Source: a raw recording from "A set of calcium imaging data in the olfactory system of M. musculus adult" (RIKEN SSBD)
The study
The authors use two-photon GCaMP imaging in living adult mice to record sensory neurons, their axon terminals in olfactory bulb glomeruli, and mitral/tufted cells, comparing activity during nasal airflow (natural breathing, artificial sniffing or continuous flow) and during odors at several dilutions.

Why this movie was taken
It is one of a series of short scans of the dorsal bulb in an anesthetized mouse. Ongoing activity is recorded; no odor is listed, and sniff times and airflow condition are not given. GCaMP3 (brighter when calcium rises) reports mitral/tufted cell dendrites in glomeruli; the mouse line is not stated. Both panels show the same 509 x 509 µm field, 1.99 µm per pixel. Left: fluorescence, lightly smoothed. Right: dF/F after a 5 µm blur; black no change, red to yellow to white increasing, blue to cyan decreasing. There are only 3 frames, 0.429 s apart (0.0 to 0.9 s). The baseline is the mean of these same frames, so colours are relative to that mean, not to a resting level. No motion or bleaching correction; too slow to resolve sniffs, and flicker or banding may be aliasing.

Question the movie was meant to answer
Without a listed odor, does fluorescence in the glomerular dendrites change between frames, and if so, where and is it alike across the field?

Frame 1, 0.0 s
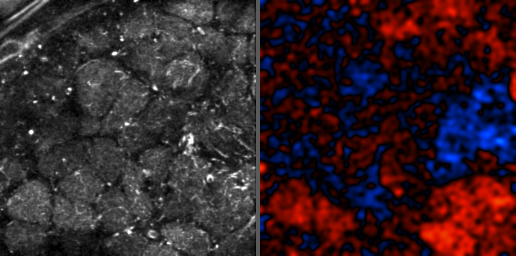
Each rounded patch of neuropil is a glomerulus, where axons of sensory neurons sharing one odorant receptor release glutamate onto the dendritic tufts of mitral and tufted cells. In other work, external tufted cells amplify this input, and periglomerular and short-axon cells inhibit locally and between glomeruli; how strongly tufted dendrites within a glomerulus excite one another is disputed (PMC8664379). A glomerulus still tends to act as a unit. Even without a listed odor, airflow acting on mechanosensitive sensory neurons (PMC7378796), spontaneous receptor firing and intrinsic tufted-cell bursting can all drive it. In rats, mitral and tufted cells kept their spontaneous, breathing-locked firing when the olfactory nerve was blocked (PMC3166066), so the bulb itself may contribute. GCaMP3 reports the resulting dendritic calcium, and the experiment asks whether this ongoing activity is shared or differs among glomeruli.

Dendritic calcium is uneven from the start. One large territory stands about 14% above its three-frame mean, a smaller one across the field and a group of glomeruli along the opposite margin about 9 to 12%, while the territory between the large patch and that margin is about 7% below. Because the lines are scanned in turn, these regions were caught at different moments, so one common rhythm could produce much of the pattern. It does not explain all of it: a sliver of tissue at the field edge is high beside a slightly low glomerulus on the same lines. Much of the remaining neuropil shows only fine mottling, probably mostly noise. Below the mean need not imply inhibition.

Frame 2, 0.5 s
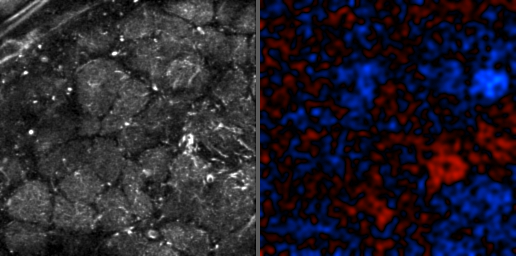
Dendritic calcium has been redistributed within one frame. The large patch that began high has dropped from about 14% above its mean to 5% below, and the smaller patch across the field, the glomeruli along the opposite margin and the sliver at the field edge have all returned near their means. Meanwhile part of the territory beside the large patch has risen into a compact, glomerulus-sized patch, about 9% above its mean. Farther from the large patch, the edge glomerulus has sunk deeper, from about 5% to 17% below, so the earlier low territory held more than one unit.

The fall probably reflects waning excitation, with calcium clearance and GCaMP3 decay; inhibition from periglomerular or short-axon cells could add to it but is not needed. The rise may be fresh receptor-axon input or a tufted-cell burst spread through the shared tuft. Highs and lows both lie roughly along scan lines, and each has moved to lines scanned earlier in the frame. A common sniff rhythm slightly faster than the frame rate could do this, so neighbours that seem to have exchanged roles may be one rhythm caught at different phases. The anatomy holds still to within a fraction of a micrometre, arguing against sideways motion, though a breathing-locked depth shift remains possible.

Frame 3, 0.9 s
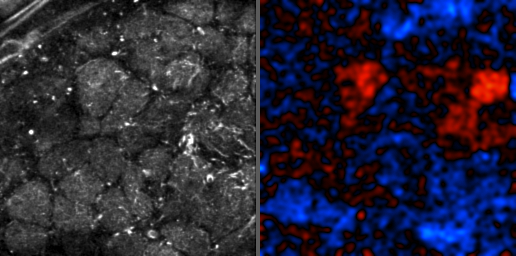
Dendritic calcium now climbs in two separated glomeruli: the compact one near the field edge, which goes from about 17% below its mean to 21% above, and one lobe of the large profile across the field, about 10% above. The tissue beside the edge glomerulus rises more weakly, to about 6%. Although some glomeruli had to exceed their mean now by construction, the edge glomerulus brightens by nearly half in raw fluorescence, so its signal really rose. The patch that peaked at 0.5 s has fallen back, the territory that started high sinks to 9% below, and the smaller patch once paired with it drops from near its mean to the same level. The glomeruli along the opposite margin fall furthest as a group, to 10 to 13% below. Bleaching may add a few percent to these steady declines.

The high band has again moved to lines scanned earlier, as expected if sniff-locked receptor input or tufted-cell bursting recurs slightly faster than the frames. The order resembles a spreading wave, but one jump per frame cannot establish propagation.

A common rhythm differing only in strength does not fit everywhere. Along the same scan lines, the sliver beyond the edge glomerulus falls to 14% below its mean as that glomerulus rises, and the other lobe of the large profile does not follow its partner. Such neighbours probably differ in phase, or carry slower activity of their own.

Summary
Each glomerulus pools axons of sensory neurons sharing one odorant receptor onto mitral/tufted dendritic tufts. Receptor input raises dendritic calcium, external tufted cells amplify it, and local interneurons restrain it; GCaMP3 reports the net result.

At 0.0 s several territories near two opposite margins, including the large patch, stood 9 to 14% above their three-frame mean, while the tissue between was below. At 0.5 s the large patch had fallen, a compact neighbour rose, and the edge glomerulus was lowest. At 0.9 s that edge glomerulus brightened by nearly half in raw fluorescence, together with one glomerulus across the field, while the early-high territories sank below their means.

Because lines are scanned in sequence, most of this pattern is well explained by a shared rhythm near 3 Hz, probably breathing, sampled at different phases. Strength differs among glomeruli, and a few neighbours on the same lines move in opposite directions, so timing or slower activity probably differs too. Inhibition and a spreading wave remain possible, but nothing here requires either.

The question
Largely answered for whether and where. Glomerular fluorescence does change without a listed odor. The clearest case is the edge glomerulus, low at 0.0 and 0.5 s and bright at 0.9 s; the large patch falls between 0.0 and 0.5 s. The change is not alike across the field: tissue on the same scan lines as the rising glomeruli stays near its mean or falls, so line timing alone cannot explain the pattern.

A difference in strength alone does not account for the opposed neighbours, but three frames cannot separate a phase difference from slow independent activity. In two faster companion scans from the same series, glomerular territories oscillate at 2.8 to 2.9 Hz, with phases differing by as much as about a quarter cycle between territories sharing scan lines, and some show slower events of their own. Unknown sniff times still prevent assigning the cause to airflow, spontaneous firing or intrinsic bursting; respiratory focus shifts and a few percent of bleaching remain possible.

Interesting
1. The high bands step steadily backward through the scan. Assuming lines run from the upper margin downward and fill the 0.429 s frame, they recur about every 0.33 s, with the lows between them. The faster companion scans show nearly the same rhythm, and rodents under anesthesia breathe at 2 to 4 Hz (PMC7378796), although slower rates are also reported (PMC3610170). Moderate confidence in breathing; test with line-timed respiration, nostril block and a calcium-insensitive fluorophore.

2. At 0.9 s the rise in the large glomerular profile stops along an oblique internal border, and that border follows a dark, fluorescence-poor seam present in every frame. The profile is therefore probably two abutting glomeruli, presumably with different receptor input, and only one was recruited. Moderate to high confidence in the boundary, moderate in two glomeruli; test with z-stacks and odor mapping.

3. Just beyond the edge glomerulus, a sliver of tissue across a dark gap does nearly the reverse: about 15% above its mean at 0.0 s, near it at 0.5 s and 14% below at 0.9 s, on the very lines where the glomerulus rises. It may be the margin of a neighbour driven at another phase, or one suppressed through interglomerular inhibition. Low to moderate confidence, since it is cut off by the field border; test by shifting the field and scanning faster.

